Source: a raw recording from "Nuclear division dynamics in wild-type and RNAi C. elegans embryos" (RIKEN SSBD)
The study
A collection of 3D time-lapse DIC recordings of early C. elegans embryos, either wild type (N2) or with one gene silenced by RNAi, made to measure nuclear division dynamics.

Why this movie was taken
It is one recording of the many, here an embryo after RNAi of gop-3 (C34E10.1); wild-type recordings in the same collection serve for comparison. It was not chosen for what it shows and may be uneventful. Imaging is label-free DIC, so there is no fluorescent marker and grey levels show optical relief. The six panels are six focal planes of the same embryo, 3.5 µm apart, in reading order; a nucleus can pass from one panel to the next. Anterior is not marked. The series has 176 frames, 40 s apart, from 0 to 116.7 min of recording; time since fertilisation is not recorded. The stated scale is 0.158 µm per pixel; frames were shrunk, and it is unsure whether this value applies before or after shrinking. Each frame was divided by its median brightness, so brightness changes between frames are not meaningful. In this copy 143 frames are missing and black, leaving about 33 usable, so many events may fall in gaps.

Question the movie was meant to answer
When, where and in what order do nuclei divide in an early embryo after gop-3 RNAi, and does this differ from wild type?

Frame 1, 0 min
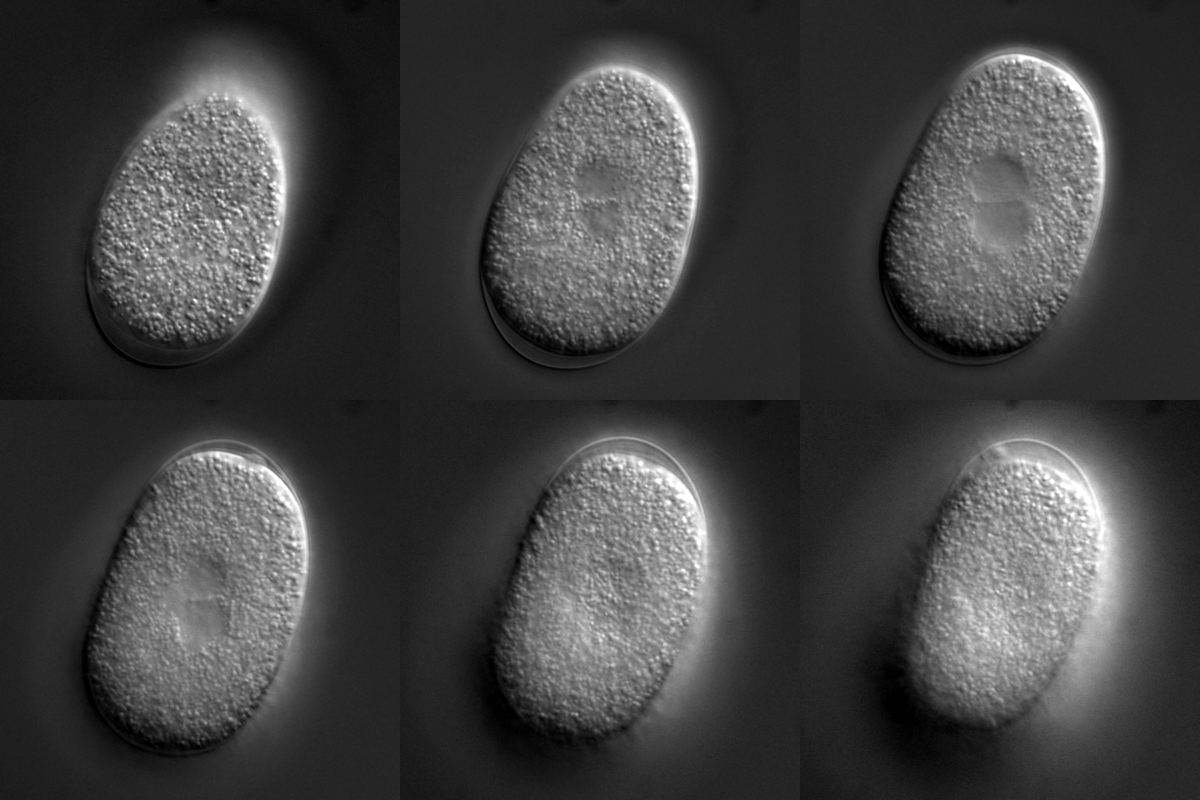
This is a one-cell *C. elegans* zygote inside its eggshell, with yolk granules and other organelles giving the cytoplasm its coarse DIC relief. Nuclei exclude these granules and appear smooth. Normally the egg and sperm pronuclei meet in the posterior half, and dynein pulling on microtubules from the sperm-derived centrosomes centres the pair and rotates it, so that the spindle forms along the long axis. Cortical PAR proteins then make the division unequal, giving a larger anterior AB and a smaller posterior P1, and AB divides first. The recording tests whether this order and timing survive loss of *gop-3*, which encodes a relative of SAM50, the machinery that inserts β-barrel proteins into the mitochondrial outer membrane. A defect could therefore act indirectly, through energy supply.

The zygote has already brought its pronuclei together near mid-embryo: two smooth discs press against each other across several focal planes, with no furrow. Both still have distinct outlines, so mitosis has probably not progressed past prophase. Their interface lies across the long axis; because the centrosomes normally sit at its edges, rotation is probably still incomplete. Meeting and most of centration have thus succeeded. A small body under the shell at one end may be a polar body, but anterior remains unassigned.

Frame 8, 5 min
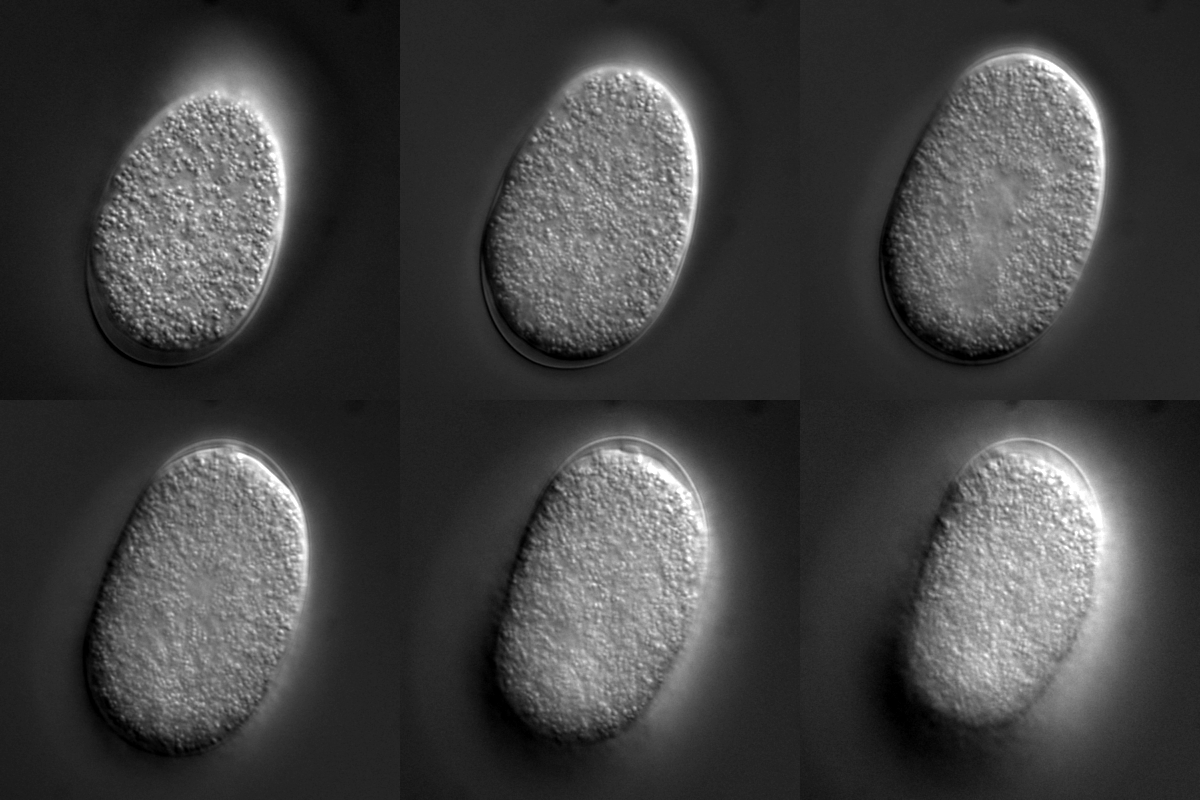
The zygote has entered mitosis: both pronuclear outlines are gone, and in the third plane granules are now cleared from a narrower band running roughly along the long axis, with a smooth patch toward each end. This is the usual DIC appearance of a first spindle, whose dense microtubules and centrosomes keep out yolk and organelles. Its lengthwise alignment means that any rotation still outstanding at 0 min was completed within these five minutes, so dynein-driven positioning evidently works after this RNAi.

The band sits slightly nearer the end opposite the possible polar body. In wild type, stronger cortical pulling at the posterior shifts the spindle that way, so that end is tentatively posterior, although the offset is small. Chromosomes cannot be resolved, so metaphase and early anaphase are both possible. The cortex shows no furrow, so cytokinesis has not visibly begun. Nuclear envelope breakdown itself fell in the gap, but going from paired pronuclei to a spindle in five minutes gives no sign of mitotic delay.

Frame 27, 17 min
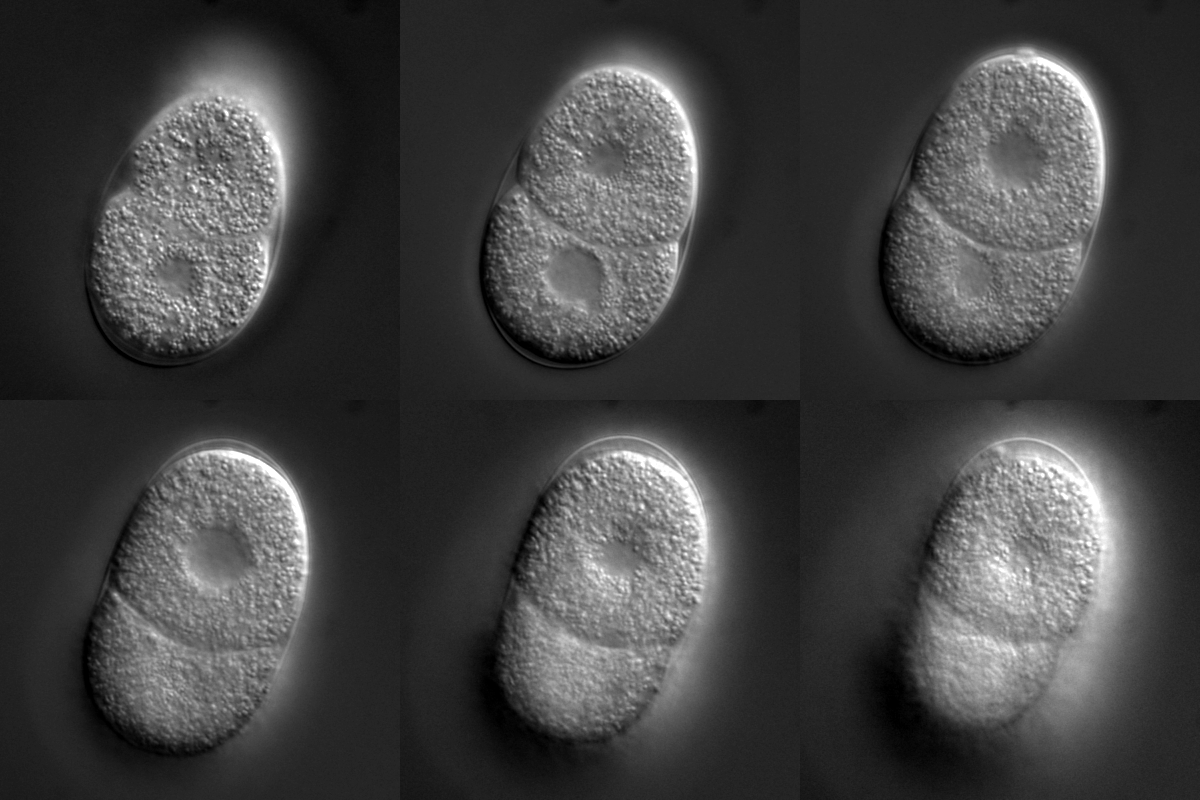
The zygote has completed its first mitosis and cytokinesis, and both daughters have rebuilt interphase nuclei. A complete boundary separates two unequal cells across the focal planes, each with one smooth, granule-free nucleus. Anaphase and furrowing fell in the gap, but a contractile actomyosin ring presumably closed between the separating chromosome sets.

The smaller cell occupies the end toward which the spindle was offset, opposite the possible polar body. This strengthens the polarity call: the larger cell is probably AB and the smaller one P1, so PAR-dependent asymmetry seems to have survived *gop-3* RNAi. AB bulges into P1 along their contact, perhaps because of differences in cortical tension or pressure.

The nuclei lie at different depths, P1's mainly in the second plane and AB's in the third and fourth, so the division may have been tilted or the nuclei may have moved since. Both still have nuclear outlines, so neither cell has visibly broken down its envelope, and division order remains open.

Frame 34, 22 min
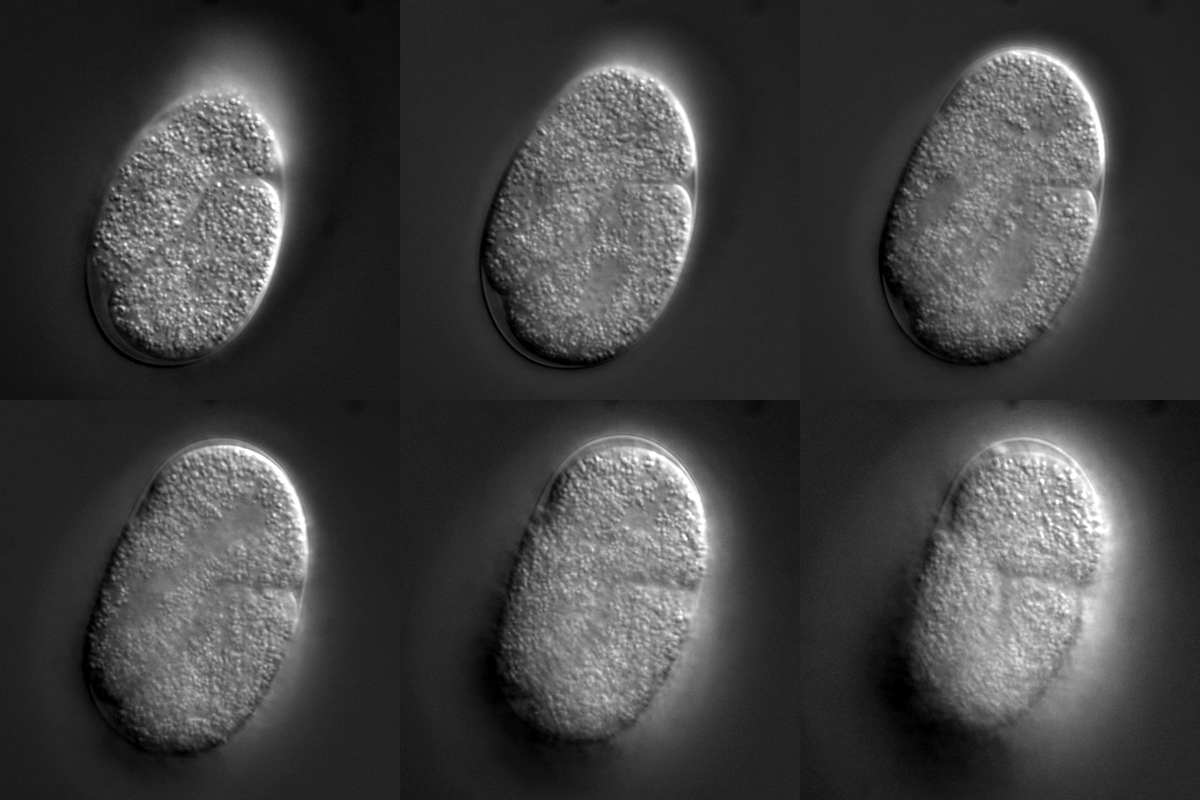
AB is dividing ahead of P1, the normal order. At 19 min AB's nucleus had already shrunk to a ragged clearing, as at the end of prophase, while P1's was still a smooth round disc. By 22 min AB's nucleus is gone, and two separated granule-poor areas lie along an oblique axis through it in the third and fourth planes, probably spindle poles in anaphase. No furrow is yet clear between them: the notch on the flank and the sharp lines in the outer planes are the border between AB and P1, which runs continuously around P1, so AB's cytokinesis has at most just begun.

The straight AB-P1 contact has become skewed: one presumptive AB daughter reaches posteriorly along one flank, while P1 reaches forward on the other. In wild type, AB's spindle starts transverse and is tilted as it elongates inside the confining shell, making the posterior daughter ABp. The same mechanics probably act here.

P1 has lost its sharp nuclear outline and contains an elongated smooth patch, so it has probably entered mitosis but shows no furrow. This staggered division suggests that PAR-dependent cell-cycle asymmetry survives the RNAi.

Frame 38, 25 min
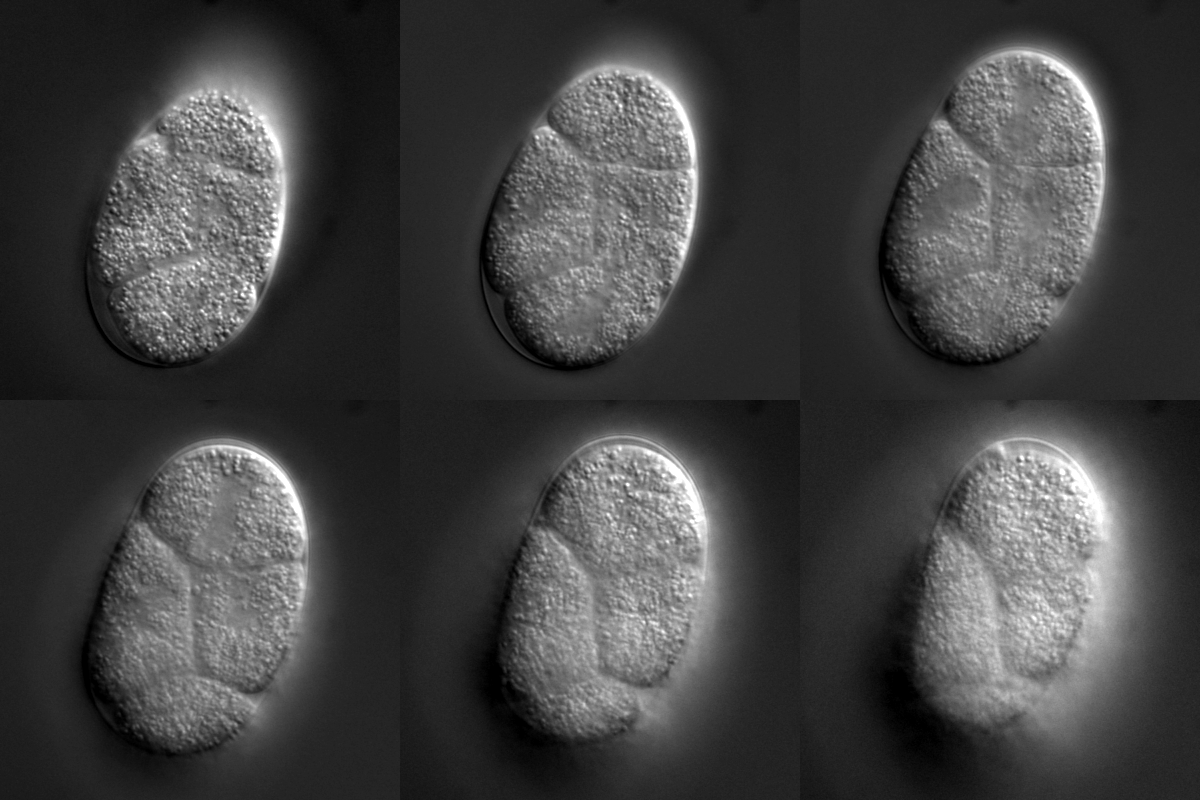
The embryo has reached the four-cell stage with a wild-type-like layout. AB's furrow has become a boundary between ABa and ABp by about 23 min, while P1 is still undivided with an elongated smooth spindle region. By 25 min a boundary separates P1's daughters, EMS and the smaller P2, across several planes. Cytokinesis in P1 therefore trails AB by roughly two minutes, similar to the wild-type lag, and confirms the order and P1's mitotic entry inferred earlier.

ABp and EMS lie side by side between ABa and P2, so dorsal is provisionally ABp's side. The skewing that began during AB's division has settled into this rhomboid as adhesion and the shell confine the cells. P2 touches ABp and EMS but appears shut off from ABa; in wild type, those contacts carry Notch and Wnt signals, which DIC cannot show.

ABp has a compact smooth area, probably a re-forming nucleus; the patches in ABa and EMS are less defined.

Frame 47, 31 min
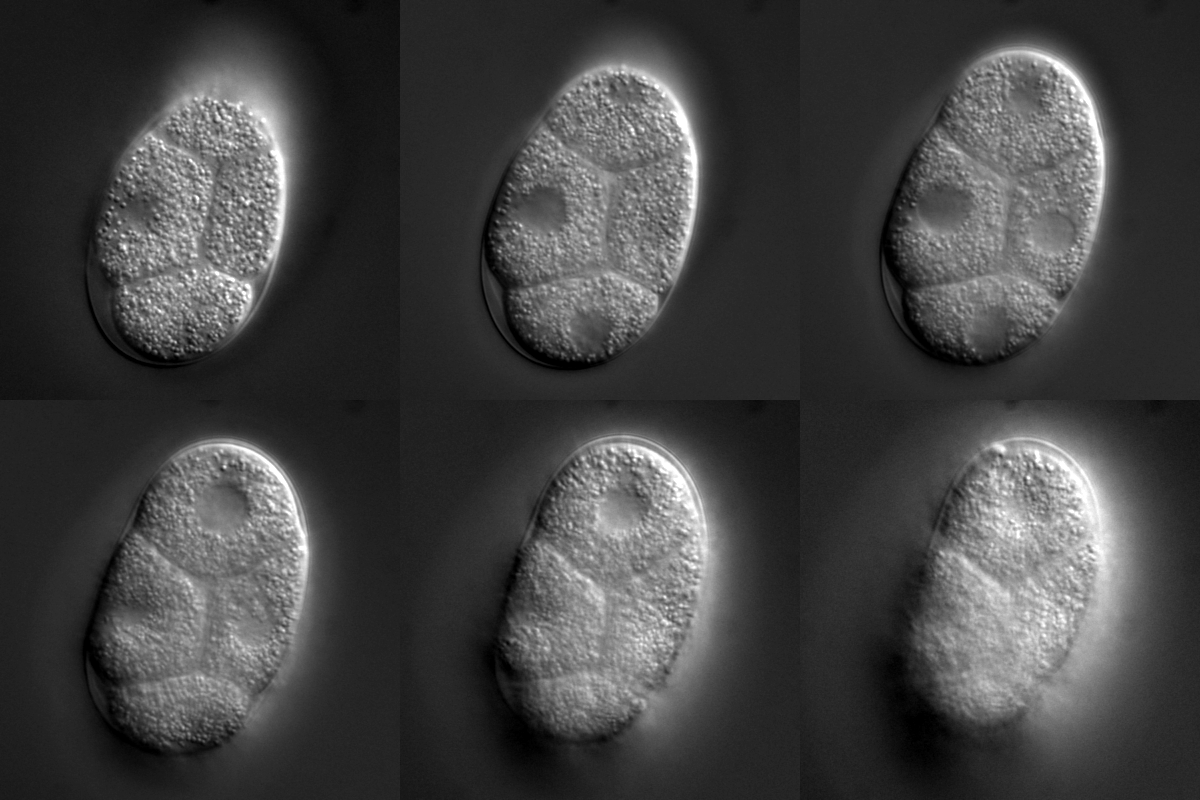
All four blastomeres have left mitosis and rebuilt interphase nuclei: the diffuse patches left by the spindles at 25 min are now distinct, granule-free discs, one per cell. Nuclear envelopes re-form around the decondensing chromosomes, and import then swells the nuclei and displaces yolk. Both divisions therefore yielded one visible nucleus per daughter. No cell shows a spindle or a new furrow.

The cells have also settled against one another. ABa now fits as a wedge between the two middle cells, whose contacts with P2 form a smooth arch; as mitotic rounding ends, adhesion and cortical tension probably rebalance these borders.

ABp's nucleus looks larger than its neighbour's and about as large as ABa's, as expected for a cell born slightly ahead of EMS. The identities rest on the divisions themselves: at 23 min P1 still formed one cell along the flank opposite ABp, and by 25 min its anterior part had become EMS. ABp's flank is therefore dorsal and EMS's is ventral.

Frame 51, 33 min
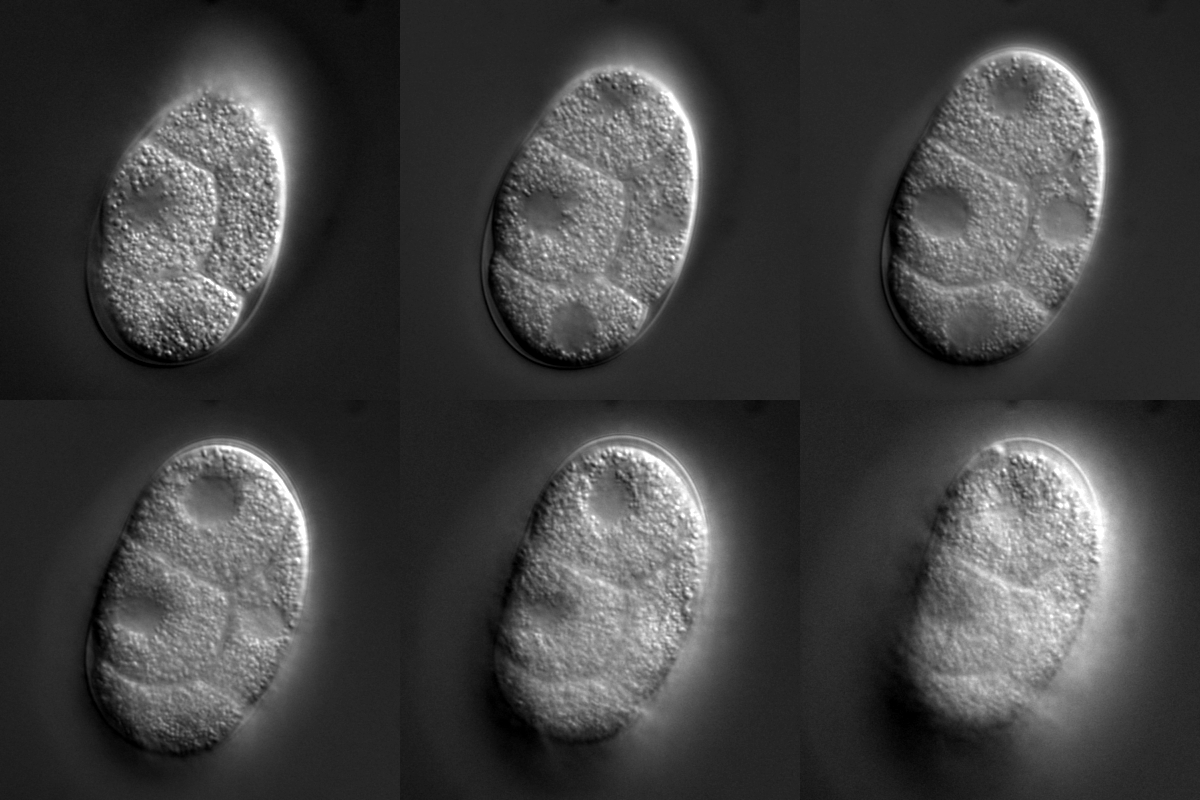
All four blastomeres remain in interphase with intact, granule-free nuclei, but they have changed shape and shifted against one another, mostly between about 31 and 33 min. ABp now bulges into EMS, and P2 has crept forward along ABp's flank. On the opposite flank, EMS reaches slightly further back. Unequal cortical tension and adhesion inside the rigid shell probably drive this; the intact nuclei argue against mitotic rounding.

ABp and P2 share a continuous curved front against ABa and EMS, whose mutual border has become faint. In wild type P2 signals to ABp through Notch and to EMS through Wnt across their contacts, and here P2 keeps broad contact with both, though DIC cannot report signalling.

P2's nucleus looks larger and clearer, probably from continued import, although movement into focus could contribute. The next division round has not visibly begun.

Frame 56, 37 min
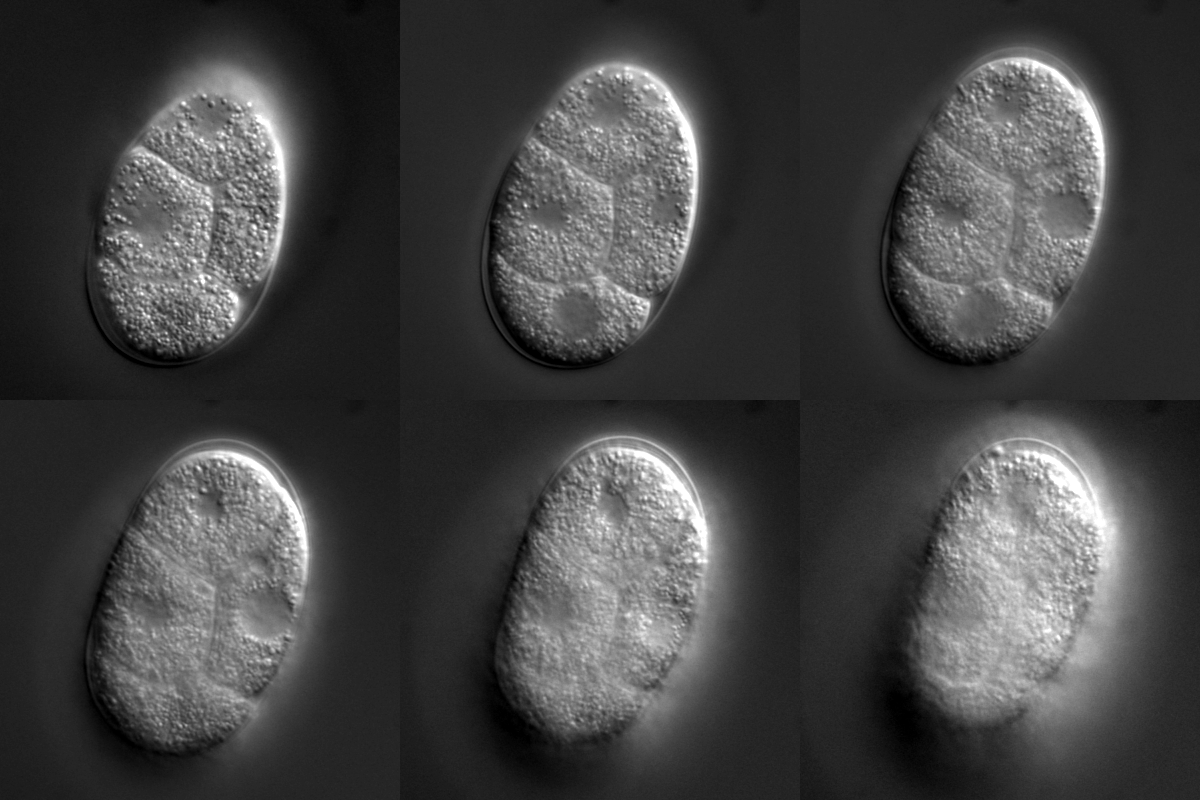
ABa and ABp have entered mitosis nearly together, while EMS and P2 remain in interphase or prophase. By 36 min, ABa and ABp have lost their large round nuclei, leaving smaller, ragged clearings. By 37 min, each cell has granule-poor patches in both shallow and deep planes, suggesting spindles that run largely through the depth of the embryo. Wild-type ABa and ABp normally align their spindles roughly left-right; a similar orientation is likely here, though chromosomes are unresolved and neither cell has visibly furrowed.

This shared timing is what sisters of the AB lineage should show, and it fits the identities taken from the previous divisions.

EMS and P2 keep smooth, rounded nuclei, so the AB-before-P1-lineage order persists. A small clearing on the anterior side of EMS's nucleus in the fourth plane may be a centrosome, suggesting preparation for division. The AB pair reached envelope breakdown about 13 min after its birth at 22-23 min. The same interval is about 11-12 min in three wild-type recordings of this collection, a difference close to the limit set by the frames available.

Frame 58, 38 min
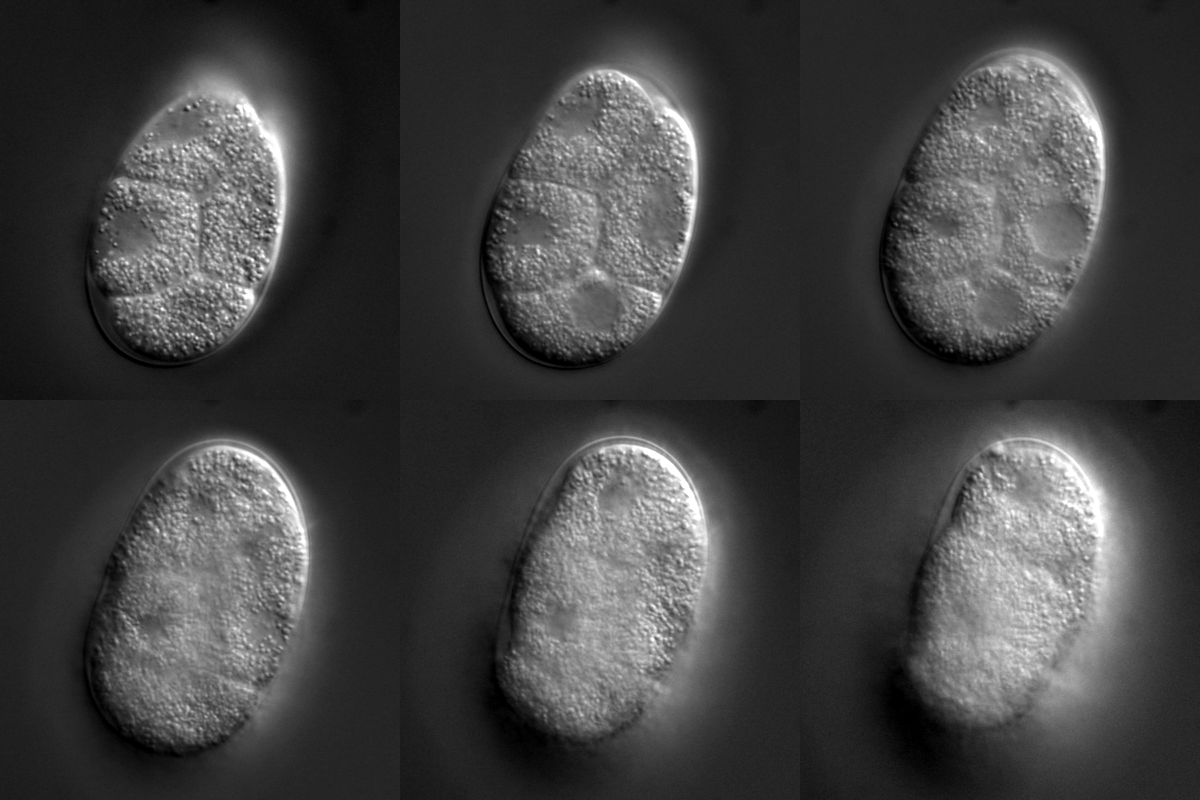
ABa and ABp have moved on to late mitosis, probably late anaphase: the granule-poor regions around their spindle poles are broader and better separated, as elongating microtubule arrays push yolk aside. ABa's shallow clearing now lies along its ABp-side flank, and its deep one sits further anterior and toward EMS, so its spindle has tilted as it lengthened. ABp's pair still runs mostly through the depth. In wild type, chiral cortical flow skews these spindles so that left daughters lie further anterior; ABa's tilt resembles that, but handedness depends on the unstated plane order. ABa's outline dips inward on opposite flanks in shallow and deep planes, possibly the start of a furrow; neither division is complete.

The ABa–ABp border has swung nearly transverse and ABp looks boxier, probably as both dividing cells change cortical tension.

EMS and P2 keep intact nuclei, preserving the lineage lag. P2's nucleus has moved up toward the ABp–EMS junction, perhaps drawn by its centrosomes before division.

